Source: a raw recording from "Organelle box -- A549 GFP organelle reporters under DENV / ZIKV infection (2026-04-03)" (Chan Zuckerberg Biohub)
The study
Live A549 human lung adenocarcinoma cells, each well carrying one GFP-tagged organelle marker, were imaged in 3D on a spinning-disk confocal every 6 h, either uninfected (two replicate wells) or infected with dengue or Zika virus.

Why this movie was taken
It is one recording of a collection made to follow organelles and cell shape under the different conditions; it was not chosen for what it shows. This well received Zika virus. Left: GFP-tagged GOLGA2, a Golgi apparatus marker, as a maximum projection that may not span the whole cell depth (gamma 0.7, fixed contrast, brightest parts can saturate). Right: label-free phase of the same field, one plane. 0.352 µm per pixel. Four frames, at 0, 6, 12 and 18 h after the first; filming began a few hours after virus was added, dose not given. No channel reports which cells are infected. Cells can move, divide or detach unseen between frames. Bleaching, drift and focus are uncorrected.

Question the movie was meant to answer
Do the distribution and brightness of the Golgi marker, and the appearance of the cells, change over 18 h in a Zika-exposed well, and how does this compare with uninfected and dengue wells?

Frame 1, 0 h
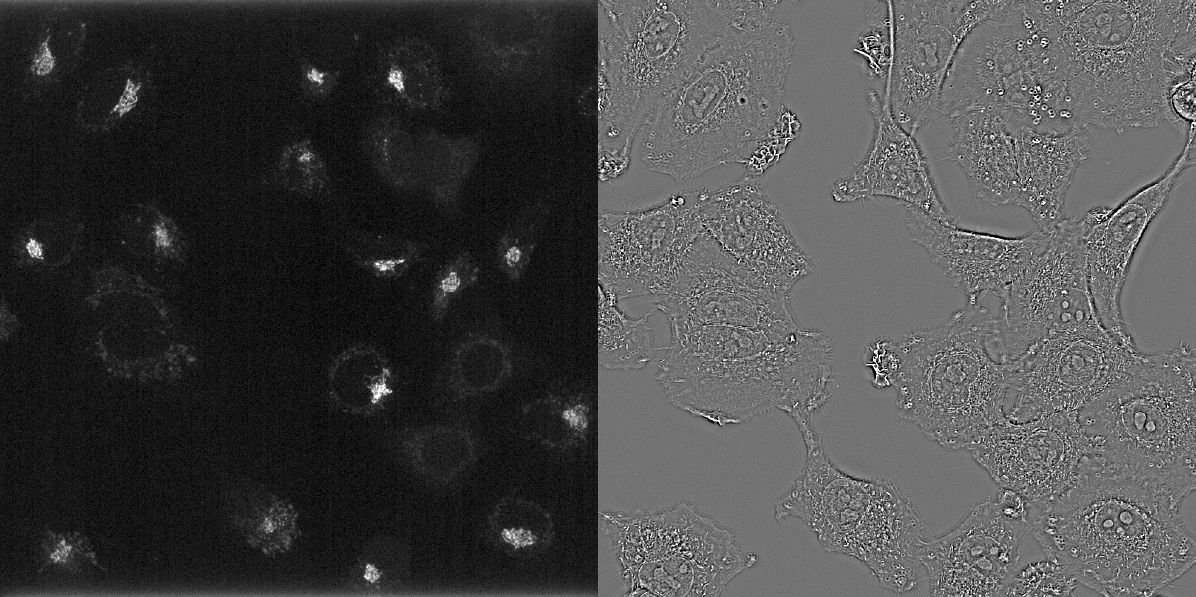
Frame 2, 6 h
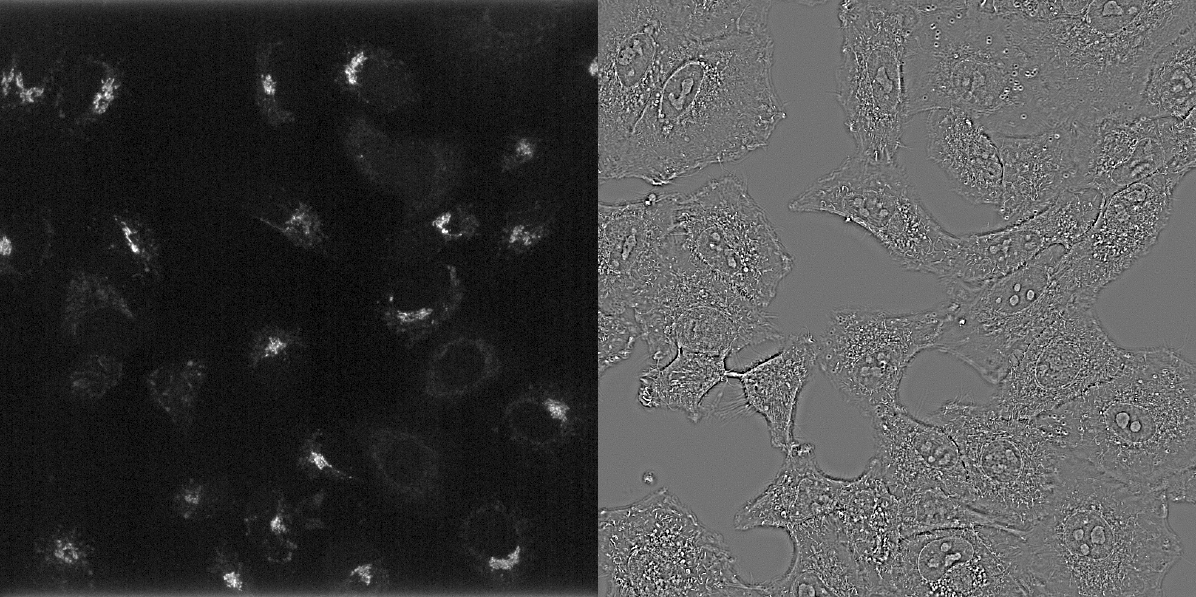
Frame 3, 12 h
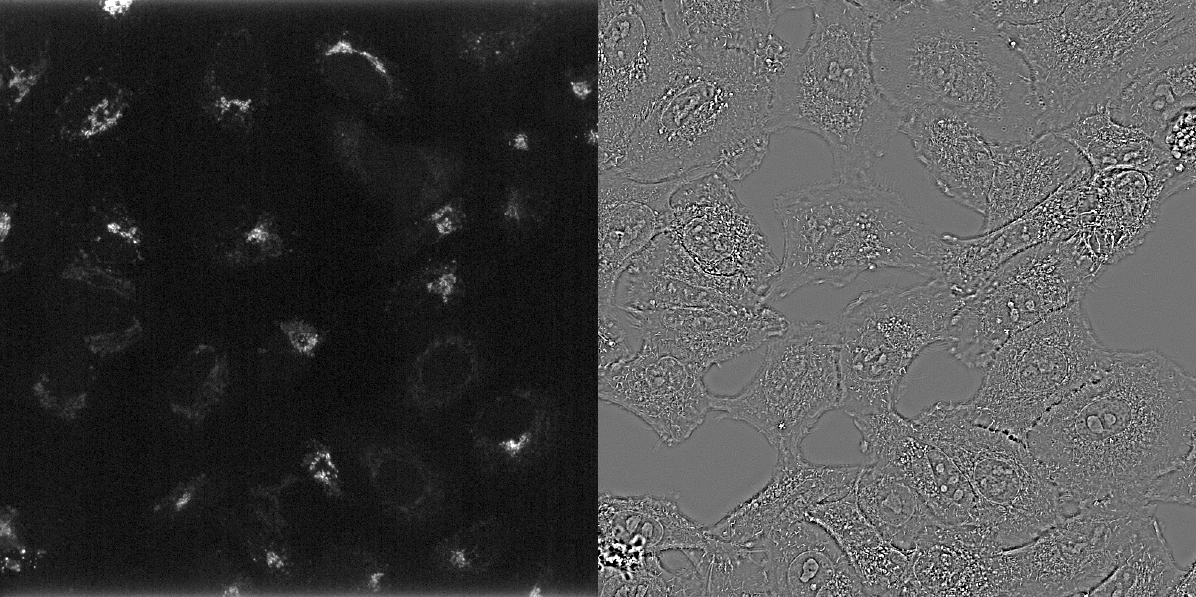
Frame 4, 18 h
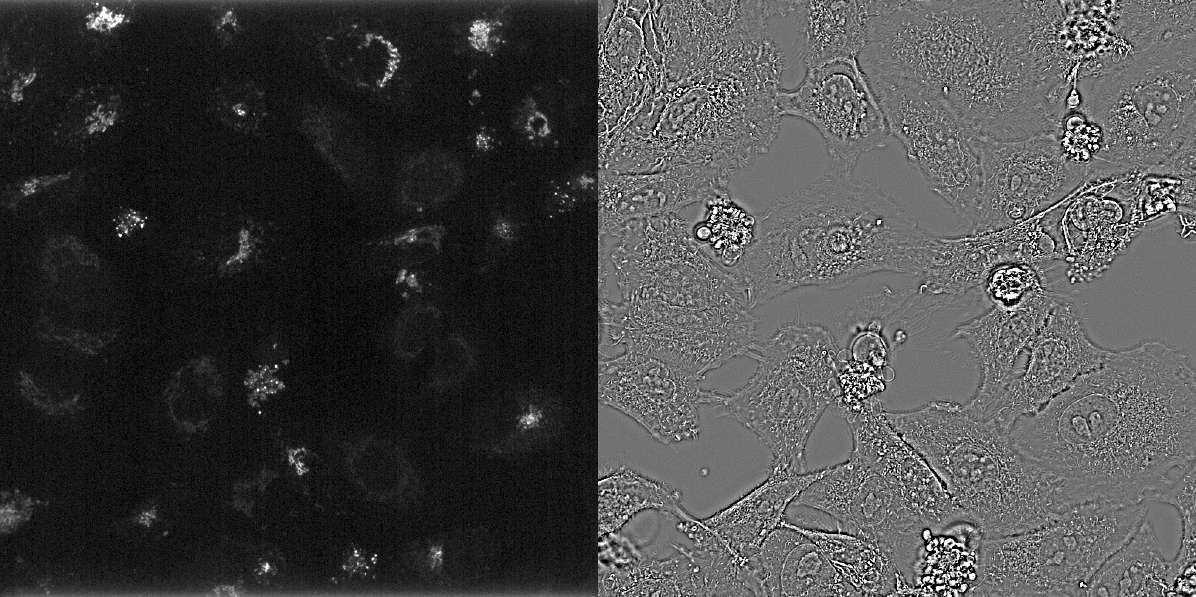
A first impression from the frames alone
A still-spread cell breaks its Golgi into beads around the nucleus without evident loss of label, after its vesicles disappear. Seen: GOLGA2 goes from a patch at 0 and 6 h to a long arc at 12 h and bright beads along the nuclear rim at 18 h, while the cell stays flat. The round vesicles seen at 0 h dwindle and are no longer evident by 12 h. The earlier notes found total GOLGA2 nearly constant. Inference: this is the best candidate here for Golgi break-up before collapse. Known: flaviviruses remodel ER and Golgi membranes, but Golgi unlinking in G2 or microtubule loss can also give perinuclear beads. The vesicles may be unrelated endosomes or lipid droplets. Cell identity across the gaps is only moderately certain.

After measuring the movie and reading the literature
A Golgi stretches and beads around one nucleus
In a well given Zika virus, one flat cell's compact Golgi spread over 18 hours into a beaded arc along the nucleus without losing label, but two cells never given virus show similar arcs, so the shape alone does not show viral damage.

The tests that would decide this claim cannot be run: no channel marks infection, cell cycle or microtubules, and filming stops before any collapse of this cell. What follows concerns one cell, compared with two uninfected ones.

Its Golgi does change. It is a compact patch at 0 h, a crescent at 6 h, a two-part arc along the nucleus at 12 h and a beaded arc at 18 h. Radius rises from 2.3 to 6.4 µm and label from 144 to 180 units, so loss of GOLGA2 is not seen, within slight saturation. "Breaks" says too much: there are 9 pieces at 60% of peak against 1 at 0 h, yet 97% of the area at a common threshold is one connected band, and a maximum projection can both merge and flatten stacks. The vesicles dwindle from roughly 30 to none clear at 18 h, where focus may contribute. A weak detector found a fall in two of three uninfected fields too, so no link to the Golgi is shown.

Controls weaken the viral reading. In uninfected2_4 one cell spreads into an arc (6.7 µm at 12 h) and partly gathers again. In uninfected2_8 another nearly rings its nucleus, with 8 pieces and a bead index of 0.263, against the target's 9 and 0.253. Both are from one well, and neither was seen starting from a one-piece compact patch. The nearest known paper, on uninfected RPE1 cells, describes the same order of shapes from G1 to G2 (PMC7290758). That this cell is in S or G2 is inference.

Several measurements go against my reading. Extended Golgi (radius over 5 µm) are 4 of 53 in ZIKV against 3 of 97 in uninfected fields at 18 h, though 0 of 39 against 3 of 65 at 0 h. Median radius at 18 h is 2.61 against 1.96 µm, and DENV 2.73. Objects in four or more pieces rise in both ZIKV fields and in DENV, and little in controls. The ZIKV and uninfected medians already differ at 0 h, there is one Zika well, and cells are not independent, so this does not show that virus caused it or that this cell is infected.

Verdict: a real shape change, over-described as break-up. Ordinary Golgi extension is the likelier cause at about 60%, viral break-up about 30%. The looser Golgi at field level merits follow-up more than this cell. The dataset's record does not report it.

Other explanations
1. Early Zika-driven Golgi break-up before collapse (about 30%). For: Zika well; median Golgi radius at 18 h 2.61 µm in two ZIKV fields (53 objects) against 1.96 µm in three uninfected fields (97), cell-level p=0.0003, DENV 2.73 µm; more extended objects at 12 and 18 h (above); objects with 4 or more pieces rise from 0.06 to 0.25 and 0.17 to 0.28 in the two ZIKV fields and 0.04 to 0.20 in DENV, against 0 to 0.02, 0.19 to 0.23 and 0.13 to 0.13 in uninfected; rounded neighbours with scattered puncta. Against: this cell's infection is unknown; it stays flat and its label rises; two uninfected cells match its shape measures; the median difference is already there at 0 h (2.42 against 2.08 µm, p=0.017); one Zika well, and cells are not independent replicates. Collapse of this cell was not filmed.
2. Golgi bent round a perinuclear viral replication region (about 5%, inferred). For: in Zika-infected SNB19 cells the Golgi lies at the core of and around the viroplasm (PMC8699624). Against: the arc follows the nuclear rim and no such mass is identified in phase.
3. Wrong cell linked across a gap, or projection creating the beads (about 5%). Against: position and neighbours match; beads are sharp and well above background.
4. Vesicle loss causally linked to the Golgi change: not shown. Isolated ring objects also fell in two of three uninfected fields (U1_5 21, 16, 14, 1; U2_4 30, 2, 1, 1; main 22, 12, 5, 1; ZIKV_3 26, 8, 2, 0); U2_8 was nearly flat (6, 3, 4, 3) and DENV_2 rose (5, 0, 15, 13). The detector is weak.

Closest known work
NEAREST: PMC7290758 (opened by keyword passages): uninfected RPE1 cells; Golgi compact in G1, extending along the nuclear envelope in S phase, largely encircling the nucleus in G2. Same sequence of shapes; differs in cell line, in having cell-cycle markers and in having no virus. Left as new: only one example in an A549 cell of a Zika-exposed well, with no infection or cell-cycle readout, so nothing established.
PMC8648732 (opened, passages): dengue or Zika at 48 h in BHK-21, Vero E6 and mosquito cells expands or disperses GM130 (GOLGA2); GOLGA2 transcript up at 24 h in BHK-21. Same marker and virus; fixed cells, other lines, later times, fuzzy cytoplasmic pattern, no nuclear-rim arc in the passages read.
PMC8699624 (opened, passages): Zika in SNB19 at 24 h, Golgi at the core of and surrounding the viroplasm; fixed, antigen-stained.
PMC7381349 (opened, passages): Zika reduces lipid-droplet number and volume (Huh-7, 24 h); relevant only if the vesicles are lipid droplets, which is not shown.
PMC10941482, PMC9263219 (abstracts only): Golgi ribbon unlinking in G2. PMC9667116 (abstract only): Zika-induced lipophagy shrinks lipid droplets.

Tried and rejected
Tests the claim needs but which cannot be run here: viral antigen, cell-cycle reporter, tubulin, trans-Golgi marker, short-interval tracking, collapse after 18 h, the raw volume. Not run: a blinded arc count over all fields, or a formal test of arc frequency.
Ring detection: LoG-averaged template, directional detector, strict rule and synthetic template found none, too many, or missed plainly visible rings; a learned template had low sensitivity, so vesicle numbers are by eye. The first Golgi script returned nothing and was rerun. A folder 'other4' was not a movie I opened; its numbers in a check are not used. The target lookup for uninfected2_8 in a check caught only parts of the arc, so the hand-boxed values of a check are used; its 6 h box there is cut by the frame edge and is not relied on.

